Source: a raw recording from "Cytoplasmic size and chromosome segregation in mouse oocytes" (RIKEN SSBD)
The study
The authors artificially decrease (halve) or enlarge (double) the cytoplasm of mouse oocytes, film them alongside controls, and test whether cytoplasmic size affects the spindle, which has no centrosomes, and the chromosomes in meiosis I.

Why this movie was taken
It is one of many recordings made to compare oocytes of different cytoplasmic size. Whether this oocyte is halved, doubled or a control was not recorded, nor was its stage at the first frame. Left panel: confocal fluorescence, maximum projection of 11 planes 4 µm apart; green (EGFP) is probably spindle microtubules and magenta (mCherry) probably chromosomes, both inferred. Right panel: transmitted light, middle plane only. Field 53 µm, 0.119 µm per pixel; 200 frames about 4.87 min apart, 0 to 968.7 min. Images are smoothed, with gamma 0.8 and fixed contrast per channel, so a weak channel may show mostly background; bleaching is uncorrected. Twenty-two frames are missing and black. Jumps of the whole field are probably microscope re-centring. It was not chosen for its content and may be uneventful.

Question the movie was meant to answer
How do the spindle and chromosomes behave over time in this oocyte, and does that behaviour depend on cytoplasmic size?

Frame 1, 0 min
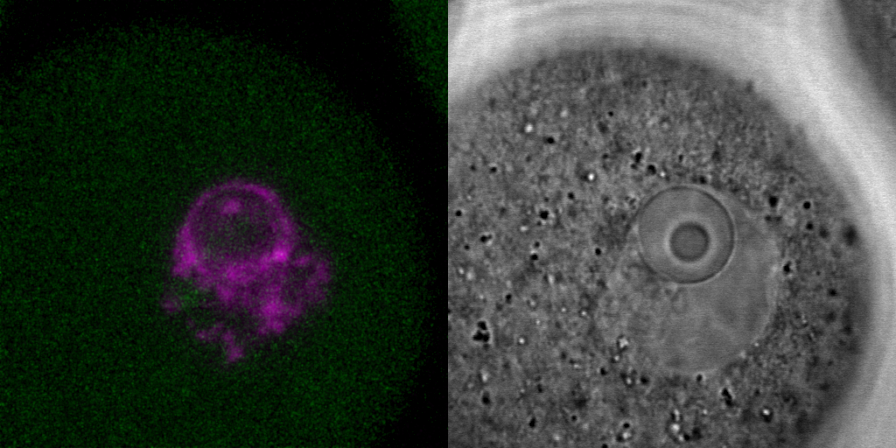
This is a mouse oocyte entering meiosis I: granular cytoplasm with a large nucleus, the germinal vesicle. The bright rim around it has no clear outer boundary, so a zona pellucida cannot be made out. Oocytes normally rest in prophase I with paired homologues held together as bivalents. When CDK1 activates, the nuclear envelope breaks down, and because oocytes lack centrosomes, microtubules assemble around the chromosomes and sort themselves into a bipolar spindle. The bivalents then align, the spindle moves to the cortex, and homologues separate into egg and small polar body. A bigger cytoplasm supplies more spindle material but also dilutes nuclear factors, so the experiment asks whether volume alters spindle building and chromosome control.

The oocyte is still at, or just leaving, the germinal vesicle stage. The nucleus survives as an organelle-free area about 20 µm wide, and its nucleolus, about 12 µm with an inner cavity, remains intact. Chromatin, the probable mCherry signal, coats the nucleolus and spreads as clumps through the nucleoplasm; a nucleolar coat typifies competent, transcriptionally quiet oocytes. The nuclear border lacks a crisp rim, so the envelope may be starting to fail or simply be out of focus. The presumed microtubule reporter is diffuse, with no spindle. The visible arc of cytoplasm fits a cell about 60 µm across. Full-size mouse oocytes are usually 70-80 µm (PMC4728387), so this one may be halved, though the cropped field cannot prove it.

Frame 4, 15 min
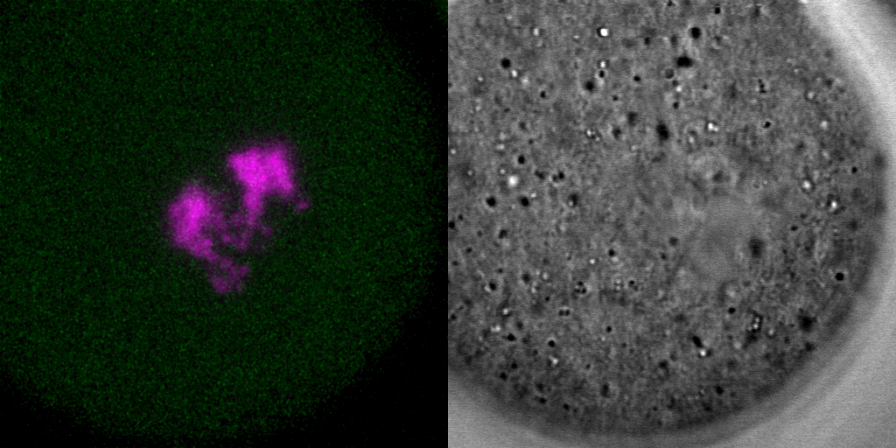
The oocyte has broken down its germinal vesicle and so committed to meiosis I, with the visible collapse between 10 and 15 min. At 10 min the organelle-free nuclear area and round nucleolus were still present, though a line crossing the nucleoplasm may have been a fold in a slackening envelope. By 15 min organelles have moved into most of that space, leaving a small clear remnant. CDK1 probably drove this by phosphorylating lamins and pore proteins, which opens the nucleus and mixes its contents into the cytoplasm.

The nucleolus has dispersed too: its chromatin coat is missing even from the multi-plane projection, so a focus change alone cannot explain its loss. Chromatin has drawn into two brighter masses joined by fainter strands, consistent with bivalents condensing. This is not segregation, because the presumed microtubule reporter remains diffuse and no spindle is visible.

The persistent nuclear area at 10 min suggests the faint border at 0 min was not yet overt breakdown.

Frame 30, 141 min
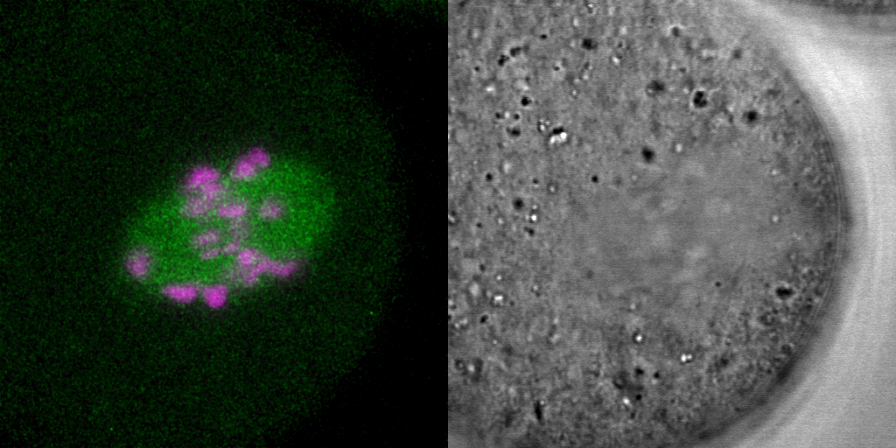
The oocyte has built a bipolar spindle without centrosomes and is now gathering its bivalents toward the middle, so it is in prometaphase I. The presumed microtubule reporter is concentrated around the two chromatin masses by 34 min and fills a rounded body by 58 min. This fits chromatin-driven nucleation, probably through Ran-GTP, helped by acentriolar organizing centres. By 78 min the masses have resolved into separate bivalents, many along the spindle surface, confirming that they were not segregating.

The spindle then elongates quickly, from about 23 to 30 µm by 97 min, probably as kinesin-5 slides antiparallel microtubules apart. It is slightly shorter by 141 min, and organelles remain excluded from it.

Alignment is slower: bivalents scattered along the spindle at 97 min form a loose central band by 122 min, but several still lie toward the pole farther from the nearest cortex. Their attachments are probably still being corrected. The spindle shows no clear migration yet.

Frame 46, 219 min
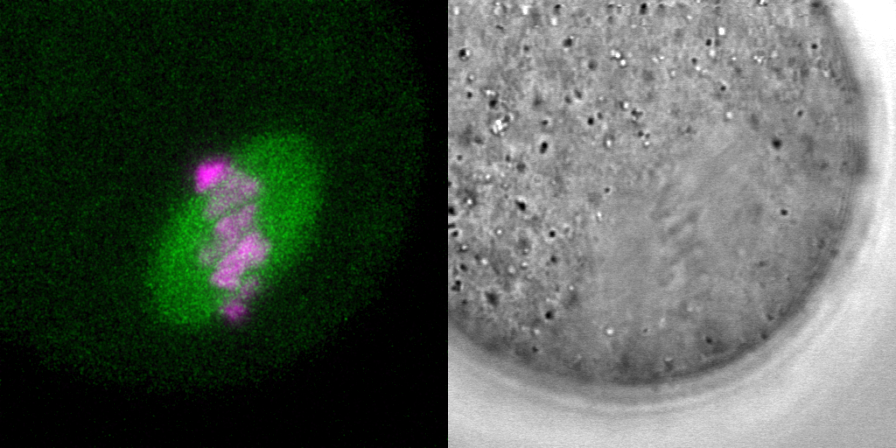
The oocyte completes most of its chromosome congression and reaches late prometaphase or early metaphase I. Bivalents still straggle toward one pole at 166 min, gather by 180 min, and form a fairly compact band by 195-219 min. Chromokinesins and microtubules pulling on paired kinetochores probably drive this; in other mouse oocytes, stable end-on attachments mature only over hours, so alignment need not mean that correction is finished. The band lies obliquely across the spindle, and bright chromatin remains at its edge. Homologues have not separated.

The spindle stays bipolar and about 25-27 µm long, but its axis turns from pointing roughly toward the nearest cortex to lying alongside it. In-plane turning of the whole oocyte alone would not change that relation, although tilting could. Neither pole has reached the cortex, so migration remains unproven.

The visible cortical curvature suggests a diameter near 60 µm, which tentatively favours a halved oocyte.

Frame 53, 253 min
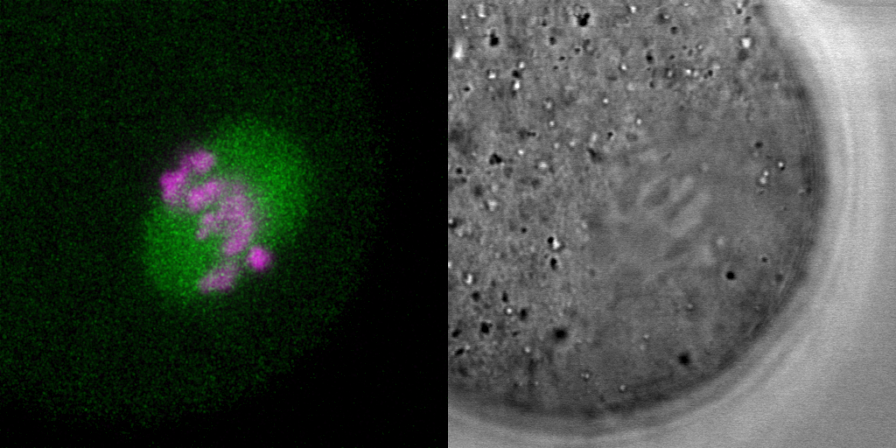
The oocyte holds its homologues together at about metaphase I while the chromosome plate reorients on the spindle. The bivalents that lay in a slanted band at 219 min gradually come to lie more nearly at right angles to the spindle axis by 253 min, as balanced poleward pulling and chromokinesin pushing would produce, although tilting could contribute. The plate is still ragged: bright bivalents persist at its edges and one lies toward a pole, so some attachments may still be maturing. Rod-like bodies at the plate in transmitted light, parallel to the axis, are probably bivalents stretched by tension across their chiasmata.

The spindle remains bipolar and barrel-shaped, perhaps slightly shorter, though tilt could foreshorten it. Relative to the cortex, one pole comes a few micrometres closer while the other recedes. The spindle has therefore shifted or turned within the oocyte, but its centre shows no clear net approach to the cortex. Actin-driven migration thus remains unproven, and anaphase has not begun.

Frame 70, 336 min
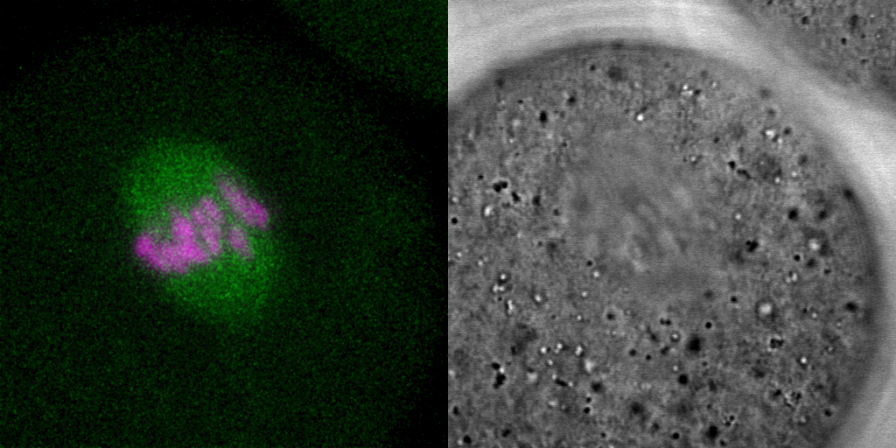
The oocyte tightens its metaphase I plate but does not start anaphase. The presumed chromosomes gather from a ragged band at 253 min into a compact plate nearly perpendicular to the spindle axis by 282-307 min, with a few stragglers. By 321 min many bivalents appear as parallel rods along the axis, as expected if opposing kinetochore fibres pull on homologues still joined by cohesin below their chiasmata. The plate looks slightly looser at 336 min, but no two separating sets have appeared. The spindle checkpoint probably still restrains APC/C, although it is not measured here.

The spindle holds a steady length of about 23-24 µm while its axis turns about 60° in the image. Its centre lies 11-14 µm from the middle of the cell until about 290 min and then only about 8 µm from it by 336 min. In projection it therefore retreats from the visible edge, so directed migration remains unproven; rolling could produce this change without moving the spindle inside the cell. Granules replace the sparse cytoplasm beside the spindle between 307 and 321 min, when the field also shifts, which fits rolling or refocusing. The wider arc of cortex still suggests a diameter near 60 µm, supporting the tentative halved reading.

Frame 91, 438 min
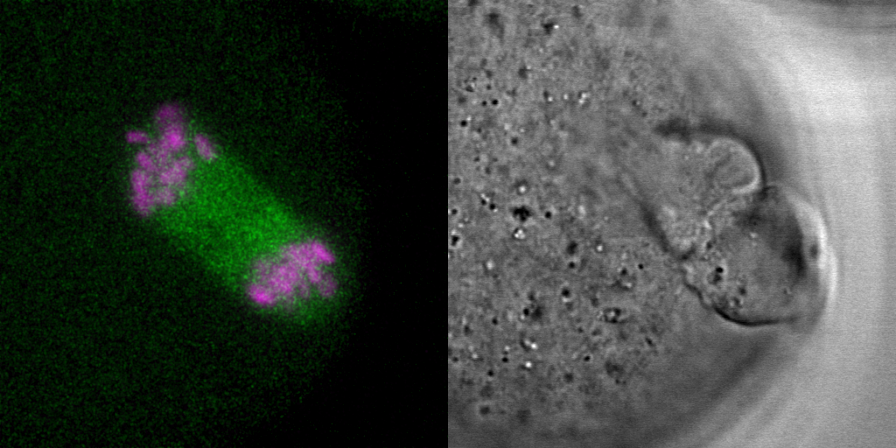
The oocyte splits its homologues in anaphase I and begins an asymmetric division. Its bivalents remain parallel rods in a ragged plate through 404 min; the plate looks narrow at 419 min but broader again at 424 and 428 min, so that tightness was brief and may be tilt. Anaphase starts between 428 and 433 min. Two chromosome sets lie about 10 µm apart at 433 min on a spindle stretched to about 26 µm, and 20 µm apart at 438 min, a separation of about 2 µm per minute. Satisfaction of the spindle checkpoint probably let APC/C destroy securin and cyclin B, so separase cleaved arm cohesin.

The inner set is the looser one, with a chromosome trailing on its spindle side at both times, but no chromatin is stranded midway. By 438 min the presumed microtubule signal fills the gap between the sets, marking a central spindle whose sliding probably helps push them apart.

The cortex bulges only after separation has begun: the imaged plane is smooth at 433 min and lobed beneath the outer set at 438 min. In other mouse oocytes, CDK1 inactivation drives actin-based spindle movement after anaphase onset that pushes the membrane out (PMC6168559), and this timing fits. The second lobe suggests actomyosin blebbing. Whether migration, elongation or both carried the spindle to the cortex remains unclear.

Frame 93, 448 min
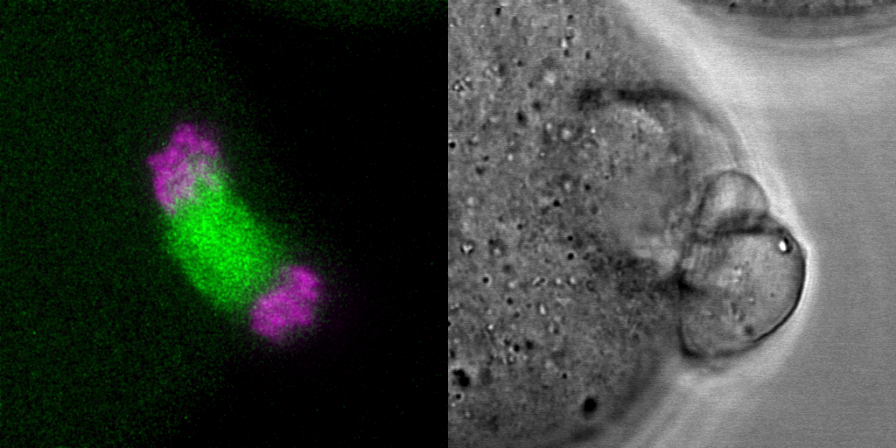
The oocyte holds its separated homologue sets about 20 µm apart and enters telophase I, reshaping the spindle for cytokinesis. Separation reaches about 21 µm at 443 min and about 20 µm at 448 min, so elongation pauses in projection after the fast first phase. Each set loses its separate-chromosome texture and packs into a compact mass, with the inner set absorbing its trailing chromosome by 443 min, so no laggard remains visible.

The presumed microtubule signal strengthens sharply between the sets, narrows slightly and fades at the outer set. This fits antiparallel microtubules being bundled, probably by PRC1 and centralspindlin, while polar fibres disassemble. The bundle also bows into the oocyte, perhaps because the furrow presses on it unevenly.

The cortical lobe over the outer set rounds to about 14 µm across and gains a sharp border with the oocyte, making it a candidate polar body; a smaller lobe persists beside it. Actomyosin is probably tightening the neck, but the thick central spindle has not become a slender midbody, so neither the final lobe nor abscission is settled.

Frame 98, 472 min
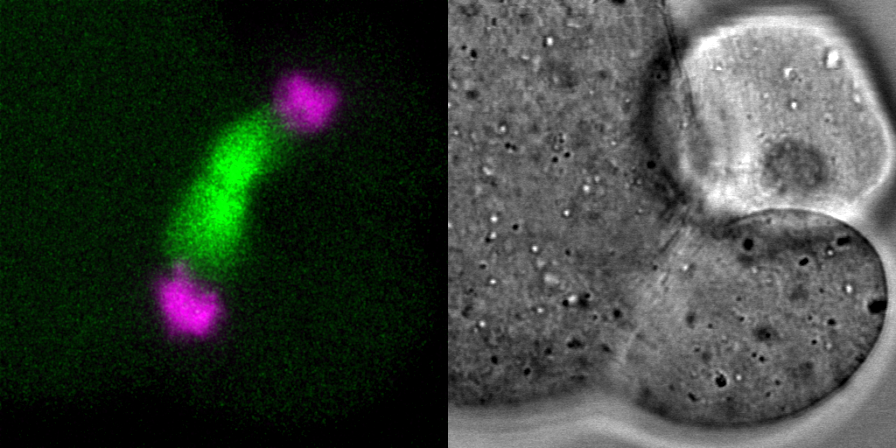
The oocyte resumes spindle elongation in telophase I while its cortex balloons into two large lobes that compete to become the polar body. The chromosome sets stay about 18-20 µm apart until 458 min, then reach about 28 µm by 472 min, probably through antiparallel sliding, although less tilt could contribute.

The spindle turns by about 60° until it lies across the bases of the lobes. The formerly inner set now overlies the newly expanded, clearer lobe, while the other has shifted to the base of the granular lobe that first covered it. Chromatin near a cortex can induce actomyosin activity through Ran-GTP, so both sets may be driving protrusion, with weakened cortical attachment allowing blebs. In activated mouse eggs in meiosis II, a protruding cortical cap and a one-sided furrow together turn the spindle (PMC3179692), and similar forces may be acting here.

The central spindle narrows and is notched near the cleft between lobes, consistent with furrow compression, and both chromatin sets become more compact. It is still too thick for a mature midbody, and abscission is not shown.

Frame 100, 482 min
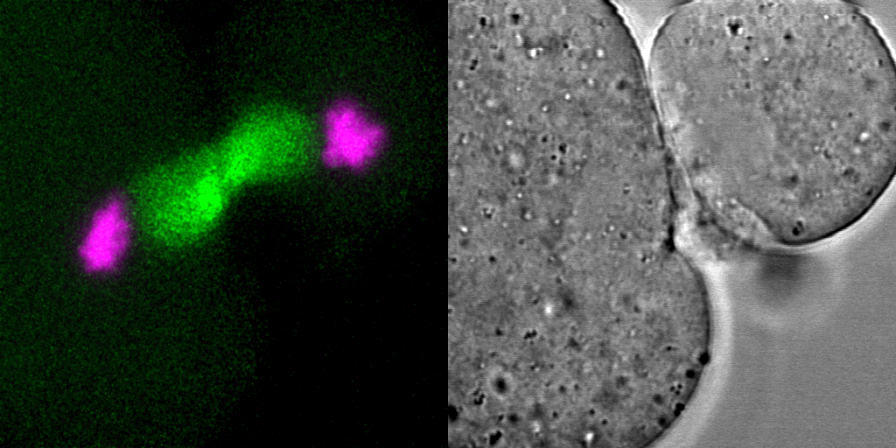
The oocyte resolves its two-lobe competition and furrows across the central spindle, still in telophase I. The clearer lobe now looks like the first polar body: it holds one chromosome set, fills with granular cytoplasm and widens from about 24 to at least 29 µm, although refocusing may contribute. The rival granular lobe flattens back into a broad bulge of the oocyte, and the other set moves deeper into the main cytoplasm. Cortical tension probably relaxed that bleb once the spindle turned to pass through the other lobe's neck.

The sets separate from about 28 to 31 µm by 477 min, then hold there. The presumed microtubules pinch to a waist roughly 5 µm wide beside the cleft, as a contractile ring would produce. A dim line crosses this waist, probably dense antiparallel overlap that excludes the reporter. A gap opens between microtubules and chromatin; polar fibres may be thinning there, although tilt could contribute. Abscission has not been shown. The polar body is large, near half the oocyte's original diameter. In other mouse oocytes its width averages about 0.41-0.43 of that diameter and above 0.5 is counted as large (PMC7341875), so this one is at the upper end rather than clearly abnormal.

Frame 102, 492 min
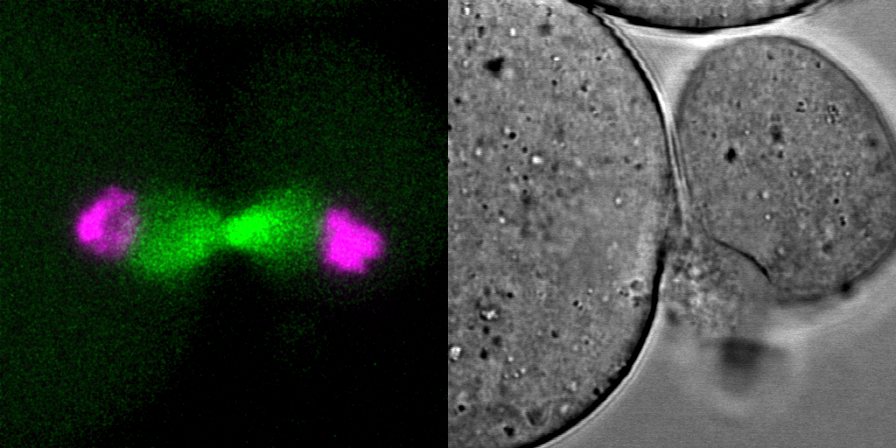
The oocyte is closing its furrow, so cytokinesis is well advanced. A contractile ring is probably squeezing the central spindle, whose waist narrows from about 5 to 2-3 µm, halfway between the chromosome sets. The presumed microtubules now fan out on both sides as an hourglass, and the brightest bundle has moved from the oocyte side of the waist to the polar-body side. Signal continues through the neck, so this is an early midbody and abscission is not shown.

The rival lobe has been fully absorbed: the notch beside the cleft disappears by 487 min and the oocyte surface rounds up, with the spindle turning to cross the boundary nearly at right angles. This supports the clearer lobe as the polar body, about 26-31 µm across and so near half the oocyte's width.

The sets end about 29 µm apart, so elongation has at least paused, although tilt may account for the small decrease. The oocyte's set now resembles an open ring, perhaps a hollow chromosome disc turned toward the viewer; its chromatin shows no sign of decondensing into a nucleus.

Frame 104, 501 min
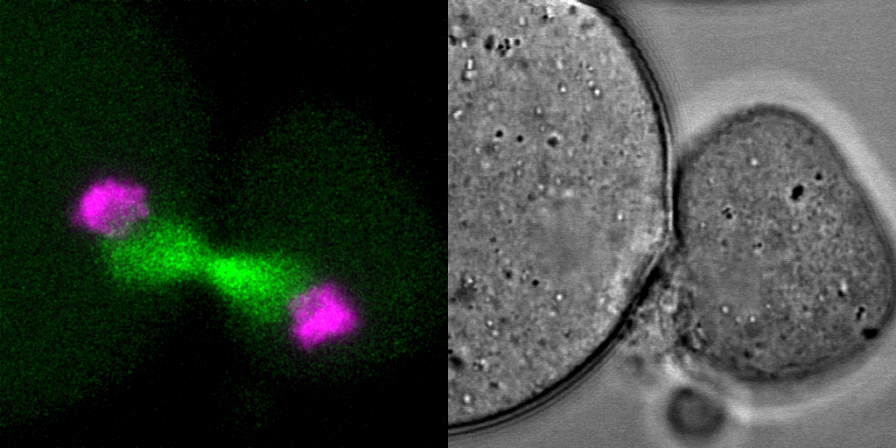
The oocyte has paused visibly in late telophase I: the furrow holds its early midbody without cutting it, and abscission is still not shown. The presumed microtubules keep a waist about 3 µm wide with signal running through it, and the chromosome sets stay about 28-29 µm apart.

The microtubule bundles reorganize instead. Their flared halves become narrower, and the oocyte side brightens relative to the polar-body side, so the hourglass is more even; bundling by PRC1 and kinesins is probable, although tilt could contribute. Signal again reaches both compact chromatin sets, so the earlier gap was temporary and need not mean that polar fibres were lost.

The spindle and polar body swing together by roughly 20°, consistent with the joined pair rolling as one body. The polar body loses its internal crease and remains about 25 by 32 µm.

No thick coat is evident around either cell, so the zona is probably absent or opened, which could help explain the free ballooning.

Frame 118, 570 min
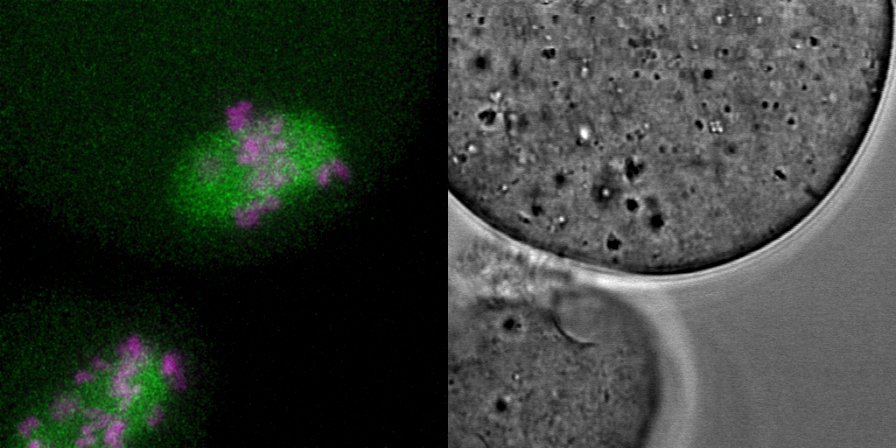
The oocyte cuts its bridge to the polar body and goes straight into meiosis II without rebuilding a nucleus in any frame, and the polar body does the same. The central spindle thins to a thread at 516 min, and its signal breaks at the neck by 521 min, while the sets drift to about 32 µm apart. By 531 min no microtubule bridge remains, so abscission has probably occurred, though a fine residual connection could go unseen. Chromatin loosens at the same time: each set frays at 521 min and by 531 min is separate chromosomes, probably sister-chromatid pairs, over a new spindle about 12-13 µm long. Disassembly of one spindle and assembly of the next thus take about ten minutes. Renewed cyclin B-CDK1 activity, with Mos-MAPK signalling, normally drives this.

The oocyte's spindle lengthens to about 20-23 µm by 560-570 min, though tilt affects that, and some chromosomes now form a loose central band while others remain at its edge and near a pole. This is prometaphase II, not metaphase II arrest.

The polar body's chromosomes stay scattered along a spindle that reaches about 20 µm. Its cytoplasm, in a cell about 27 µm across, is evidently sufficient for assembly. Its surface is scalloped at 531-535 min and largely smooth by 560 min, suggesting that cortical contractions relax.

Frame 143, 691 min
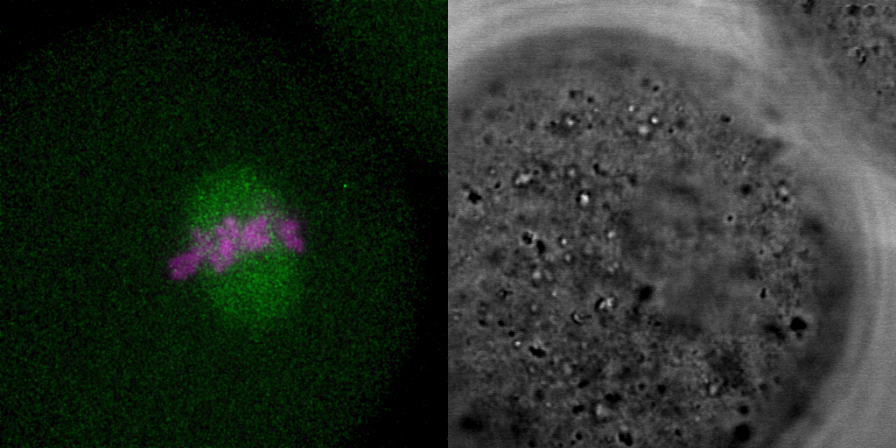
The oocyte aligns its meiosis II chromosomes and then holds them, as expected of metaphase II arrest. The presumed chromosomes gather into a slanted central band by 589 min and a compact plate across the spindle by 623-633 min. The plate looks broad and loose again at 643-647 min, then narrow by 657 min; tilt or late adjustment of attachments could explain this brief change. About an hour passes after 633 min without sister separation, and no nucleus reforms. Emi2 probably restrains APC/C, keeping cyclin B and securin high until fertilization.

The spindle settles at about 18-19 µm, shorter than the 23-24 µm of metaphase I. The plate spans roughly 14-16 µm, so its outer chromosomes overhang the spindle's sides, and it is slightly tilted at 691 min.

The spindle stays roughly parallel to the nearest visible cortex as it turns about 70° by 633 min, suggesting that the oocyte rolls. Its centre then lies nearer the middle of the cell profile, from about 16 to 7-9 µm away, though projection and tilt could mislead; stable cortical anchoring is unproven.

The polar body's chromosomes remain scattered at 589 min, before it leaves view. The cell that then appears beside the oocyte lies on the opposite side, so it is probably another oocyte.

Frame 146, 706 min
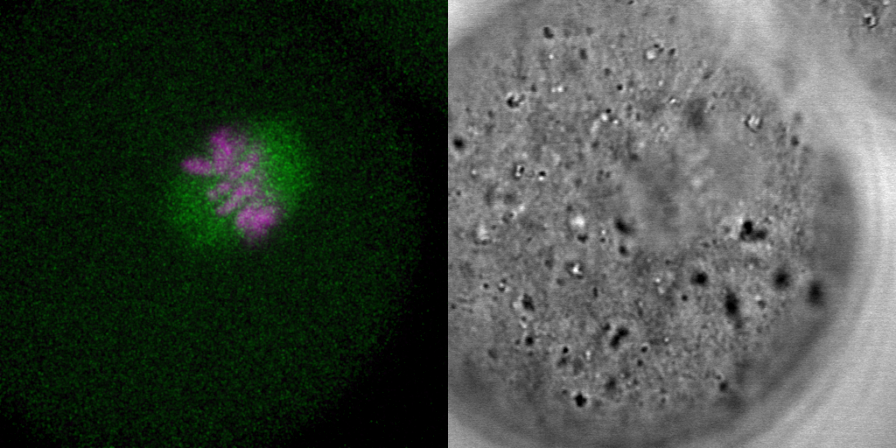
The oocyte remains in metaphase II, holding its sister chromatids together while the spindle turns. The plate and spindle axis swing together by about 70-75° in the image over 15 min, about half of it between 696 and 701 min, so the spindle behaves as one mechanically coupled body. Organelle positions also change, which makes rolling of the whole oocyte likely, although refocusing or spindle rotation through the cytoplasm cannot be excluded. Near the middle of the cell profile, the spindle could still lie beneath cortex above or below this plane, so its distance from the visible edge says little about anchoring.

The presumed chromosomes form a compact plate at 696 min that appears more open by 706 min, with small rods roughly parallel to the spindle axis and one projecting from an end. Tilt could expose them, and the rods fit sister pairs under tension. The spindle stays roughly 18-19 µm long and no two sets separate, so anaphase II has not begun.

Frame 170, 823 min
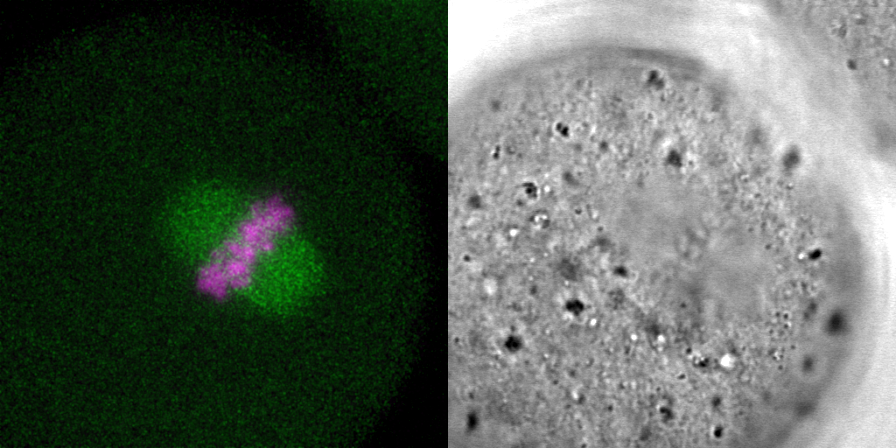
The oocyte stays arrested in metaphase II, its sister chromatids still together about three hours after the plate became compact at 633 min. The presumed chromosomes look most spread out at 725 min, then form a narrow, nearly straight band across the spindle by 803-823 min, with no stragglers. Some tightening is possible, but tilt probably explains most of this: the same plate looks broad when seen obliquely and thin edge-on. That supports the tilt reading at 706 min. Emi2 probably still holds APC/C inactive.

The spindle and plate swing together by about 110° between 745 and 803 min, then partly back. Organelles are reshuffled while the neighbouring cell stays put, so the whole oocyte probably rolls. The spindle keeps two clear, organelle-free halves and measures about 18-20 µm, so its steady state persists through the turning.

The cytoplasm now fits a diameter of about 58 µm, slightly below the 59-60 µm of meiosis I, as expected after a polar body has left. This remains compatible with a halved oocyte.

